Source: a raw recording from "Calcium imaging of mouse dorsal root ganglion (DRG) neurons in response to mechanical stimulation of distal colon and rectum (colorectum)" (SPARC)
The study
The authors image whole DRGs (T12 to S1), ex vivo and still connected to the colorectum, while stimulating it mechanically (distension, mucosal shear) and then chemically (acidic hypertonic solution, inflammatory soup), to characterise colorectal afferents and map where their cell bodies lie.

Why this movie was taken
It is one of many recordings, collected across animals, ganglia and stimuli, and was not chosen for what it shows. It films the S1 DRG of mouse 20200206 (female, 16.7 weeks, saline group). The stimulus, read from the file name, is mucosal shear: fluid flow along the colorectal lining. VGLUT2 sensory neurons express GCaMP6f (brighter when calcium rises); only a small share of a ganglion's neurons serve the colon. Widefield. Top: fluorescence, reduced in size. Bottom: same field, aligned, each spot's rise over baseline relative to its surroundings (black none, white 4%), lightly smoothed; field-wide changes are hidden, and focus shifts, movement or debris can also light it up. 175 frames, 0 to 34.8 s, one in 12 kept, so brief events can be missed. Stimulus onset and scale are not recorded; the record's frame rate does not fit this file.

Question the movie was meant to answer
Do any neurons in this ganglion change calcium during mucosal shear, and if so, where and when?

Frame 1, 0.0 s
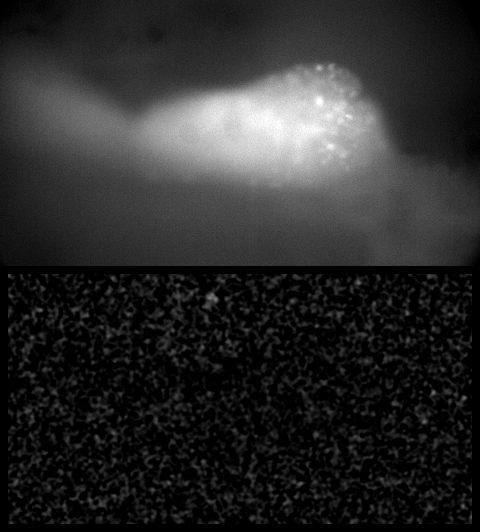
The S1 dorsal root ganglion holds the cell bodies of sensory neurons, each sending one axon branch to the periphery and another to the spinal cord. A few of these neurons innervate the distal colon and rectum. Fluid shear along the lining should deform their endings and open mechanically gated channels. If spikes follow and reach the soma, voltage-gated calcium channels open and GCaMP6f brightens within a fraction of a second, then fades more slowly as calcium is cleared. The recording asks whether any soma here does this.

At the start, the ganglion appears quiet. Individual somata are resolved mainly at one rounded end, where they stand out as small bright spots; the rest of the swelling glows diffusely, probably from neurons and axons above or below focus, and it narrows into what is likely a root or nerve. A bright soma is not necessarily an active one, since resting brightness also reflects how much indicator it expresses and how well it is focused. In the rise-over-baseline map, no cell in the resolved cluster exceeds the noise. The one faint patch maps outside the ganglion, in the dark surround, so drifting material is more likely than a neuron. Whether shear has begun is unknown.

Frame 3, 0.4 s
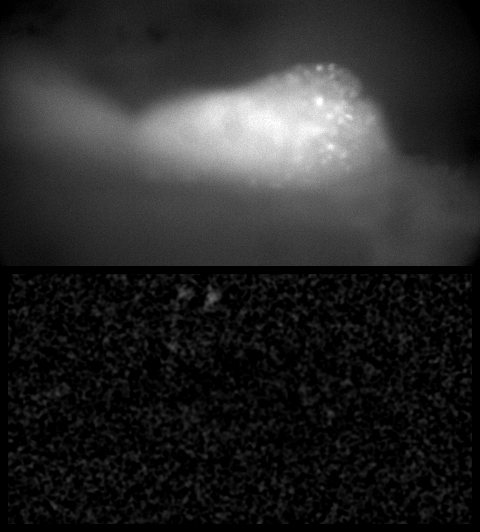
No neuron in the resolved cluster shows a strong calcium rise over these 0.4 s. The somata at the rounded end keep their relative brightness, and the map over nearly all of them stays at noise level. The one exception is a very faint spot over a bright soma in the cluster's lower part, which has just reached the edge of the flicker. GCaMP6f brightens quickly enough that a strong burst of spikes would probably have begun to show by now, so the other colonic neurons in focus here are either not firing or firing too little to register. That is not yet evidence against shear sensitivity, since the fluid may not be flowing.

The faint patch beyond the ganglion's edge persists and is joined by a weaker neighbour, so it is more than pixel noise. Both lie in the dark surround, where no cell bodies are visible, and their irregular outlines do not resemble somata. Drifting material remains the likelier cause, although out-of-focus tissue cannot be excluded.

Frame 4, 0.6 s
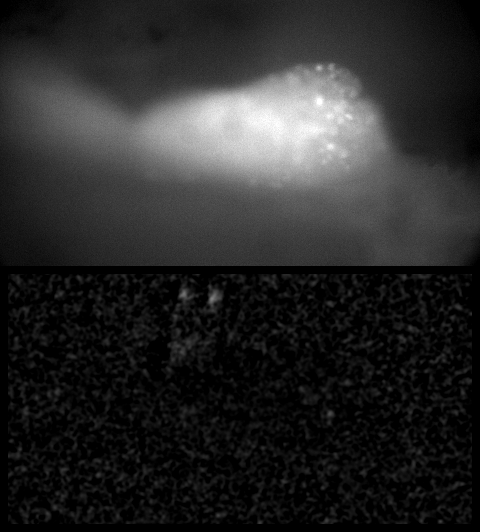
One resolved neuron may be mildly active, while the ganglion itself lies still. In the lower part of the cluster, the faint spot seen at 0.4 s has strengthened and now stands clearly above the flicker over a single bright soma. A few spikes, each adding calcium before the last has been cleared, could hold GCaMP6f at such a small, steady rise. Because the rise was already present when filming began to resolve it, its start cannot be tied to any stimulus, and its neighbours show no clear rise.

A diffuse rise has also appeared along the ganglion's upper margin, near the narrowing toward the presumed root, beside an area with almost no rise. The somata and the tissue outline have not moved measurably, so a shift of the whole ganglion does not explain it. The two patches in the dark surround strengthen at the same time, and the dark specks there are creeping slightly. Loose material moving across the margin fits this better than neurons firing.

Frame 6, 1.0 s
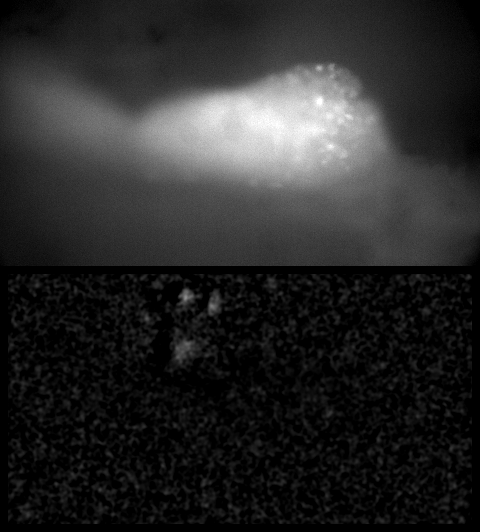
The candidate soma in the lower part of the resolved cluster keeps a small calcium rise but does not build a response. It is as strong at 0.8 s as at 0.6 s, then dips at 1.0 s to just above the flicker. Firing at a low rate could do this, since GCaMP6f sags within a few hundred milliseconds whenever spikes thin out. The ganglion is not moving, so displacement of a bright cell is a weak alternative here. No neighbour joins in, and nothing suggests that shear has recruited the cell.

The rise at the ganglion's upper margin condenses into a brighter patch, while the area beside it stays unusually low and the two patches in the surround persist. The ganglion's other edges and bright somata show no matching change, so the cause is local. Out-of-focus material drifting in the bath across the margin fits best. Neurons or axons below focus could brighten diffusely, but would not explain the patches beyond the tissue.

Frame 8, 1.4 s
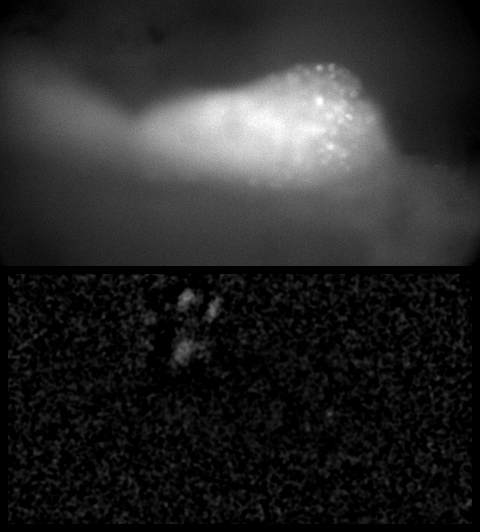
One neuron, the candidate soma in the lower part of the resolved cluster, still carries a weak calcium rise at 1.4 s. It has stayed above the flicker over the same bright cell since about 0.4 s, dipping at 1.0 to 1.2 s and recovering now, so pixel noise is an unsatisfying explanation. The signal does not climb, whereas a sustained spike train would be expected to add calcium faster than the cell clears it. Sparse ongoing firing, or a resting calcium level that happens to be slightly raised, could give such a flat signal. The tissue is not moving, so displacement is unlikely. Its neighbours stay at background, so there is no sign of a shared response to shear.

Beyond the ganglion, one of the two patches creeps toward the tissue while the other barely moves, and the patch at the upper margin stays in place. A calcium rise in a fixed soma would not travel, so this supports slow drift of out-of-focus material, though what it is cannot be told.

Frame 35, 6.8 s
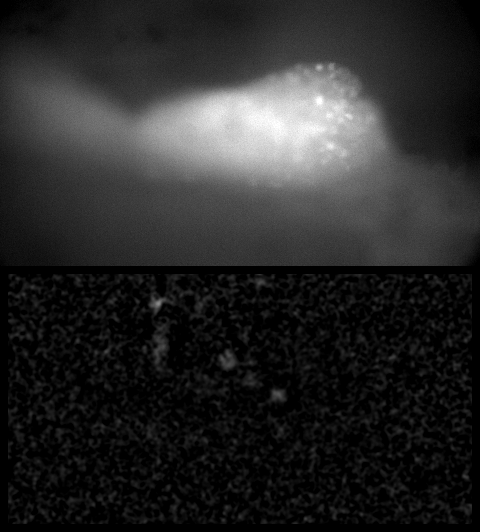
A group of neurons begins to respond just as the ganglion is pushed. Until about 5.4 s it lies still. It then shifts by a small fraction of a soma's width and does not return, probably because flow through the attached gut has started, although no onset is recorded.

Within half a second, soma-sized spots emerge in the diffusely glowing part, where single cells are blurred. The one in the ganglion's middle appears at 6.0 s and climbs by over 1% by 6.8 s. Others follow at fixed sites between it and the upper margin. There, what looks like one spot shifting is two neighbouring sites, one rising at 5.8 to 6.4 s and the next, nearer the presumed root, from about 6.4 s. Out-of-focus neurons starting to fire would do this, their calcium accumulating faster than it is cleared. Uneven displacement could light up the marginal pair, but is a weaker explanation for the central spot.

The candidate in the resolved cluster behaves differently: its weak rise peaks near 3.2 s, declines from about 4 s and is lost by about 6.0 s. That neuron was active before the push and was not recruited by it. The bath patches change shape and place with the push, so they report movement.

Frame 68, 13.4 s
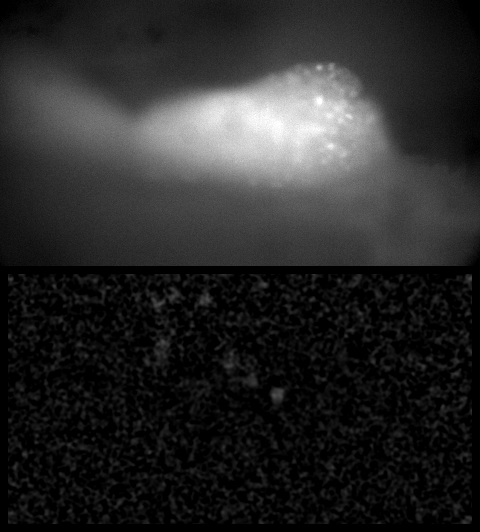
Several neurons now carry calcium rises together, which is what recruitment of shear-sensitive afferents would look like. Around 7 to 9 s at least five round, fixed sites are lit: the central one, one between it and the upper margin, two just inside the margin, and one nearer the presumed root that peaks at 7.6 to 8.8 s and fades by about 10 s. In the lower part of the resolved cluster a further compact soma brightens from 7.6 s, peaks at 9.6 to 10.8 s and sinks toward the flicker by 13.4 s. The central site stays up throughout, sagging at 10.4 to 12.0 s and recovering by 12.4 s, as a neuron would that slowed and then fired again. The rises are small, about 1 to 2.5%, partly because most of these cells are out of focus.

The ganglion is meanwhile being rocked about every 1.2 s, probably by pulsed flow. The patches at the margin and in the bath swing with this rocking, whereas the central site and the one beside it do not follow it. Their differing onsets and decays also fit separate neurons better than one displaced tissue. Their link to shear is likely rather than proven, because flow was not recorded.

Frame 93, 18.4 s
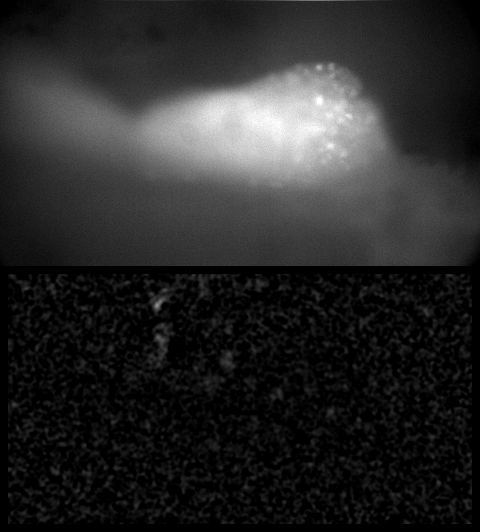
The response is now declining, neuron by neuron, while the ganglion is still being rocked. The central site is at its strongest again from 13.4 to 15.2 s, then drops to about half within 0.4 s and lingers weakly at 18.4 s. The site between it and the upper margin holds until about 16.4 s. Neurons adapting to continued shear would behave this way, firing less so that calcium is cleared faster than it enters. A displaced structure settling back is less likely, because the displacement itself persists.

The candidate soma in the lower part of the resolved cluster is active again, standing weakly above the flicker for much of 14.0 to 18.4 s over the same bright cell. Its timing differs from that of the other sites, so it may be firing on its own rather than following the stimulus. A small spot just inside the upper margin also returns at 18.0 to 18.4 s.

Beyond the ganglion and at its upper margin, the patches strengthen together near 17.2 s, almost vanish by 17.8 s, then return displaced toward the presumed root, with the dark flank switching to the opposite side. That reversal marks back-and-forth movement, not calcium, probably driven by pulsed flow.

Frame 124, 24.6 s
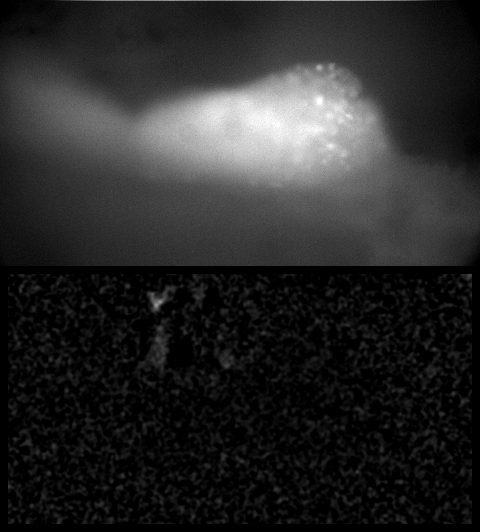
The neurons that responded earlier have fallen quiet although the ganglion is still being rocked. The central site sinks into the flicker by about 20 s, and the candidate in the resolved cluster fades after 18.4 s. Because the displacement continues unchanged, their earlier rises are hard to explain as displaced structures. Adaptation to continued shear is the likeliest reason.

Small, brief rises remain. A site between the middle and the resolved cluster brightens for about half a second near 20.0 s, and one just inside the upper margin at 20.2 to 21.4 s; a few spikes each would suffice. At the neighbouring marginal site, which was lit at 6.8 s, a round spot is absent from 23.2 to 24.0 s, then emerges at 24.2 s and persists to 24.6 s. A neuron firing again could do this. However, the spot comes as the rocking reverses and lies on a steep edge, so movement may contribute.

The patches at the margin and in the bath reverse at about 23.6 to 23.8 s and return by 24.4 s, their dark flank switching sides about every 1.2 s. With no heartbeat or breathing ex vivo, pulsed bath or luminal flow is probable.

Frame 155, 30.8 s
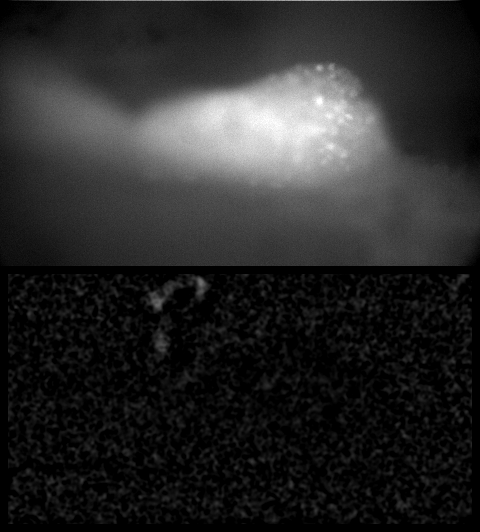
The ganglion comes to rest during this interval, and nearly all its neurons are quiet. The rocking has its last beat near 26.6 s and dies out at about 27.5 s, after which the tissue settles back to where it lay at the start. The simplest reading is that the flow has stopped.

One brief calcium rise stands out: the site between the middle and the resolved cluster, which flickered near 20.0 s, brightens clearly at 27.0 to 27.8 s. It is compact, fixed and outlasts the last beat, so a short burst of spikes is plausible. It could be a response to the end of flow, spontaneous firing, or an effect of the tissue settling. The site nearer the presumed root is weakly lit at 25.8 to 27.2 s, and the small round spot at the upper margin reappears near 26.0 s and is gone by 27.8 s. The bright somata at the rounded end keep their relative brightness, and the candidate in their lower part and the central site stay silent.

From about 30.0 s, a patch in the bath and, slightly later, the patch at the margin strengthen together while the ganglion itself is still. Loose material swaying beside the tissue fits this, not calcium.

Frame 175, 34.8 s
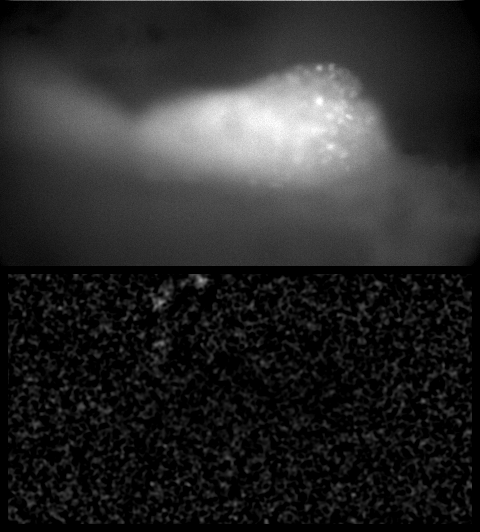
The recording ends with the ganglion at rest and its neurons nearly silent. From 33.4 to 34.8 s the somata at the rounded end hold their relative brightness, and the candidate in their lower part and the central site stay within the flicker. One faint exception is a spot just inside the upper margin, at the site lit at 20.2 to 21.4 s, which shows weakly at 33.8 to 34.2 s. The tissue is not moving then, so a few spontaneous spikes in a neuron there are possible, though the signal barely clears the noise. The stronger flicker at 34.8 s spans tissue and bath alike, so it is noise, not widespread firing.

The patch at the margin and the nearer bath patch are both weak at 33.4 s, strengthen together by 33.8 to 34.0 s and persist more faintly to the end, while the other bath patch stays visible. With the ganglion still, this points to loose material swaying in the bath.

Quiet neurons are expected if the flow stopped when the rocking did, at about 27.5 s. Their silence now therefore does not argue against shear sensitivity; the rises at 6 to 18 s are the part of the record that bears on it.

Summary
The S1 ganglion holds sensory neurons, a few of which supply the colorectum. Shear should open mechanically gated channels in their endings, and spikes reaching the soma would raise calcium and brighten GCaMP6f. The ganglion lies still until about 5.4 s, is then displaced slightly and rocked about every 1.3 s, and returns to rest at about 27.5 s, which probably marks the flow. From about 6 s, soma-sized spots light up at fixed places: one in the middle (6.0 s to about 19 s), one between it and the upper margin (6.2–16.4 s), two just inside that margin, one nearer the presumed root (7.2–9.6 s), and one in the lower part of the resolved cluster (7.6 to about 11 s). Most are blurred, and rises are only about 1–2.5%. They fade while the rocking continues. Another resolved soma was weakly active before the flow (0.4–5.4 s) and again at about 14–18.4 s.

The strongest changes, at the margin and in the bath, swing with the rocking and are movement, not calcium.

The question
Yes, probably. Several neurons raise calcium from about 6 s, mostly in the blurred middle and just inside the upper margin, with one in the resolved cluster, as 6.8, 7.8, 9.8 and 13.4 s show; by 20–26 s most have faded. Movement explains this poorly: the middle site and its neighbour do not follow the rocking and fade to or near baseline while the displacement persists. In two other shear recordings of this ganglion at other focal depths, the same places rise at 5–6 s, and one marginal site climbs by about 10%. The marginal pair here is less certain, because its edge is steep. Flow onset is inferred from the displacement, not recorded. In a companion recording, probably distension, the ganglion shifts in four steps of about 5 s, matching this group's earlier distension protocol (PMC6513768), so displacement is a fair stimulus marker. Few spikes and deep neurons could still be missed.

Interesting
First, the middle site and its neighbour fall quiet before the flow seems to end, as adapting mechanosensitive afferents would. I am fairly confident of the decline, less so that it starts at the endings. Repeating the flow after rests of different length, with the pump or luminal pressure logged, would separate adaptation from fatigue.

Second, the rises here are near or below the criterion in earlier work from this preparation, 3% within 200 ms (PMC6513768), yet one marginal site far exceeds that size at another depth. A single focal plane may therefore miss responding cells; imaging all planes during one stimulus would give the true count. In that study, mucosal afferents were about 20% of S1 colorectal neurons and none answered both flow and distension (PMC6513768). Some of these sites also brighten weakly during distension, but the tissue moves more there, so I hold that lightly. Retrograde tracing from the colon and a calcium-insensitive reference dye would test it.

Third, one site between the middle and the cluster brightens at 27.0–27.8 s, just as the rocking stops. An off-response, spontaneous firing and settling tissue all fit; my confidence is low. Stopping the flow at varied times would tell.

